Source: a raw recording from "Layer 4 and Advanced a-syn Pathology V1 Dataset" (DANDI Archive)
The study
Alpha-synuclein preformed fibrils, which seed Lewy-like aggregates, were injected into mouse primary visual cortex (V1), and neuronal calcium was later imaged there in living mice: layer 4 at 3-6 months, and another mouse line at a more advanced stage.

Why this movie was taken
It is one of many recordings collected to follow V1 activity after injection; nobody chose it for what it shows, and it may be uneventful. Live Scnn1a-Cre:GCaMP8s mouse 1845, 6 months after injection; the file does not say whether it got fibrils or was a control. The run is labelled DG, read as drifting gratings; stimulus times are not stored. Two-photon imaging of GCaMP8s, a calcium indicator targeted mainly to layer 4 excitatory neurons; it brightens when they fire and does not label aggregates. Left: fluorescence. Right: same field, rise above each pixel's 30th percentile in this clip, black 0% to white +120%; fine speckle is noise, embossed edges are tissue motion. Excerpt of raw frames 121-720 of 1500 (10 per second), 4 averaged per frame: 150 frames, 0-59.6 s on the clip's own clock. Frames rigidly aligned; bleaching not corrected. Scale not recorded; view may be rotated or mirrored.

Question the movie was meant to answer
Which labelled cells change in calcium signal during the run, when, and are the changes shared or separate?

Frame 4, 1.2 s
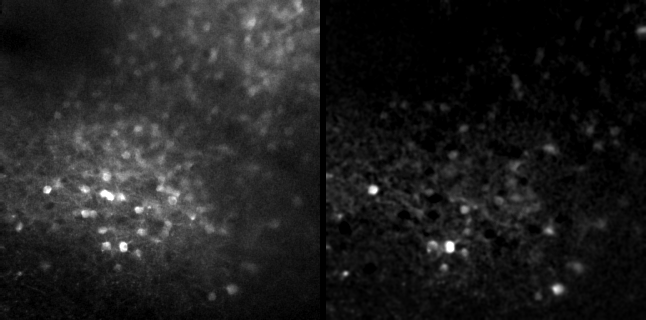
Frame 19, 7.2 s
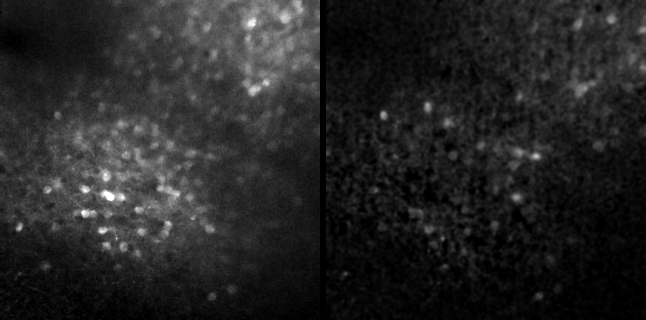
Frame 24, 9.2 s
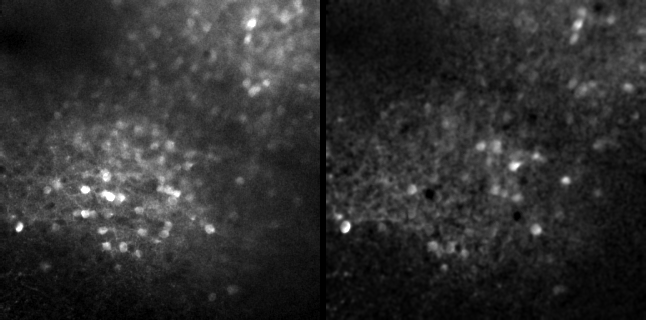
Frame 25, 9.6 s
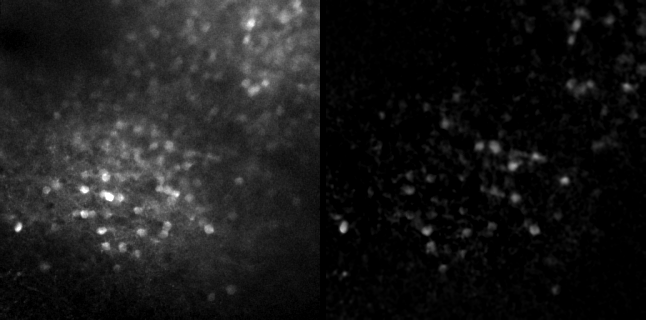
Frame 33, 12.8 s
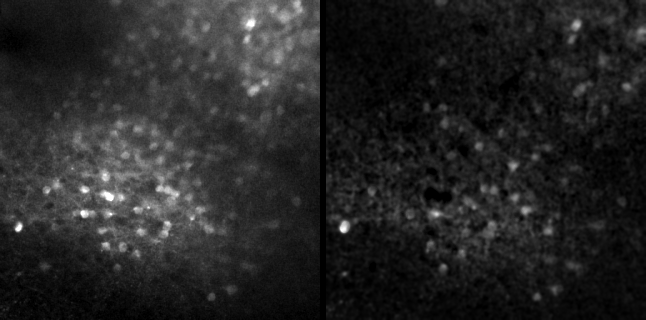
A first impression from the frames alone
Some neurons and the strongest haze peaks recur about every 16 s, suggesting a fixed sequence of four 4 s epochs. The notes report a 4 s rhythm but no longer cycle. The outer far-side soma is active at about 8.4-10.0, 25.2-26.0, 40.8 and 57.2 s. The opposite-flank soma saturates or is strong at 12.8-13.6, 29.6-30.0 and 45.2-45.6 s, with other bouts at 9.2 and 57.6 s that are three 16 s cycles apart. Lower-edge somata are active near 1.2, 16.8, 33.2 and 49.2 s. Prominent haze falls near 9.2, 24.8, 40.8 and 57 s, and quiet phases near 22.0, 38 and 53.6 s. Drifting gratings are often shown as an ordered set of directions, and selective V1 neurons would then return once per set. My inference is that single cells mark stimulus identity while the haze marks each presentation, which would allow stimulus order to be partly recovered without stored times. It is post hoc, covers fewer than four cycles, and many cells (the row soma, the inner far-side soma) do not follow it.

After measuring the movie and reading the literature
No general 16-second cycle; a 4-second rhythm
Activity in this movie follows a steady 4-second rhythm, probably set by a repeating visual stimulus, but the proposed 16-second repeat is clear in only one of the four cells named for it and weak in overall brightness, and it is not seen across the 166 cells measured or in the five other movies.

Two tests that would decide this could not be run: the analysis of all 1500 raw frames, and a comparison with the stimulus log, which is not stored. What follows rests on one 60 s excerpt per movie.

The 4 s rhythm is solid. Whole-field brightness has its best period at 4.00 s, with about a fifth of its detrended variance, and 5 of 5 grating movies share it; the one spontaneous movie, from another mouse, does not. That gratings cause it is inferred.

The 16 s layer is weak. Of the four somata named for it, one clearly repeats: the outer far-side cell peaks at 9.2, 25.6, 40.8 and 57.2 s, though its 32 s autocorrelation (0.82) exceeds that at 16 s (0.48). The flank cell is near baseline at 29.6-30.0 s; the bright soma there is the row cell. The two lower-edge cells have different times and no 16 s repeat. Two results favour the reader: the row soma has 0.33 at 16 s, and brightness folds at 16 s better than shuffled epochs (p about 0.02, one of seven cycles tried). No other movie repeats the fold.

Across the population, 16 s ranks eighth of eleven lags in this movie. Fifteen of 166 cells prefer it, against 17 expected from shuffles, and the 16 s contrast is not significant in any of six movies. Planted 16 s cycles were visible when 40% of cells carried them, not reliably at 10-20%, so a cycle in few cells is not excluded.

The cells here lean to 32 s: 60 of 166, with 24 expected, and 55 of 210 in mouse 1160. Eight epochs of 4 s would give this. But the population contrast at 32 s loses significance under a stricter shuffle (p 0.14 and 0.087), the sister run favours 20 s and the 3-month run 36 s. A fixed order of eight and a block-shuffled set both stay open. Published layer 4 work used eight directions in pseudo-random blocks, so a fixed order cannot be assumed.

In-plane motion does not carry the rhythm, while a sharpness measure covaries with brightness, so focal change is not fully excluded. Frame averaging did not create a 4 s rhythm in the spontaneous run, but a 60 s excerpt could by itself make a few peaks look 16 s apart.

The ordinary account is stimulus-paced activity with tuned cells. The fibril question is untouched, as the mouse's treatment is unknown.

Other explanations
1. Fixed sequence of four epochs, about 5%. For: outer soma, global fold. Against: predicts low similarity at 12 and 20 s; 16 s is below both, and 15 of 166 cells prefer it.

2. Fixed order of eight directions, about 30%. For: 60 of 166 cells best at 32 s. An orientation-tuned cell would then return at 16 s. Against: sister run favours 20 s (54 of 205), 3-month run 36 s (69 of 208); lag-32 pair values uneven, 0.06-0.21.

3. Block-shuffled set of about eight, about 40%. For: favoured lag differs between runs; such designs are in print. Against: simulation gives a plateau from about 28-32 s, not a peak at 32 s.

4. Slow drift or arousal giving chance spacing, about 25%. For: slow ramps in cells; the spontaneous run shows strong clustering of epochs. Against: no 4 s rhythm there.

5. Tissue motion, unlikely for in-plane shifts: residual shifts carry 2% or less of variance at 4 s and autocorrelate 0.06 or less at 16 s. The sharpness measure does covary with brightness (r -0.56, also -0.66 in the spontaneous run), as haze would cause, so focal change is not fully excluded; its own 16 s autocorrelation is 0.07.

6. Clipping: outer soma in 4 frames, flank 25, inner far-side 48, row 56. It flattens heights, not timing. No repeated frames.

7. Processing: 4-frame averaging gives 0.4 s bins, so 4 s is exactly ten bins, but the same processing gave no 4 s rhythm in the spontaneous run. The 60 s excerpt of 150 s allows fewer than four 16 s cycles, so it could produce apparent 16 s spacing. The brightness panel was used, so the 30th-percentile projection could not create it.

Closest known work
PMC6971207 (opened by passages), the nearest: layer 4 Scnn1a-Cre calcium imaging in mouse V1; eight grating directions, 3 s on and 5 s grey, pseudo-random in blocks, six repeats. Same: area, cell type, stimulus class. Differs: 8 s epochs, known stimulus times, one-photon endoscope, no fibrils.

PMC6448874 (opened by passages): V1 two-photon at 10 Hz, eight directions, order randomised in each repetition; a fixed order cannot be assumed.

PMC4040453 (opened by passages): template-matching and Bayesian decoding of eight grating directions from V1, with known labels.

PMC8643497 (search opening only): cortical activity in vivo after intrastriatal fibrils; different question.

Nothing is left as new biology; a 16 s cycle is not established.

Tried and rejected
Raw brightness autocorrelation: 16 s is a local high (0.37), but 4, 12, 20 and 28 s are peaks too and 32 s is 0.47 after detrending.

Detrending alone lowered 8-16 s similarity in every movie including the spontaneous one, so it was not used as evidence; a comb measure replaced it. The earlier per-cell count (1 of 48 cells best at 16 s, 30 of 48 at 32 s) has that bias, as the spontaneous run also gave 10 of 28 at 32 s; the comb count with shuffles replaces it.

The first planted control was too weak; larger one in a check.

Matching cells to the sister run: the best field match to this movie is 0.11, no better than unrelated mice (0.09-0.14), so cells were not matched. Unshifted correlation of the mean images is 0.37, which mostly reflects broad shading.

A common start time across runs was rejected: 4 s phase differs between movies (0.1-3.8 s).

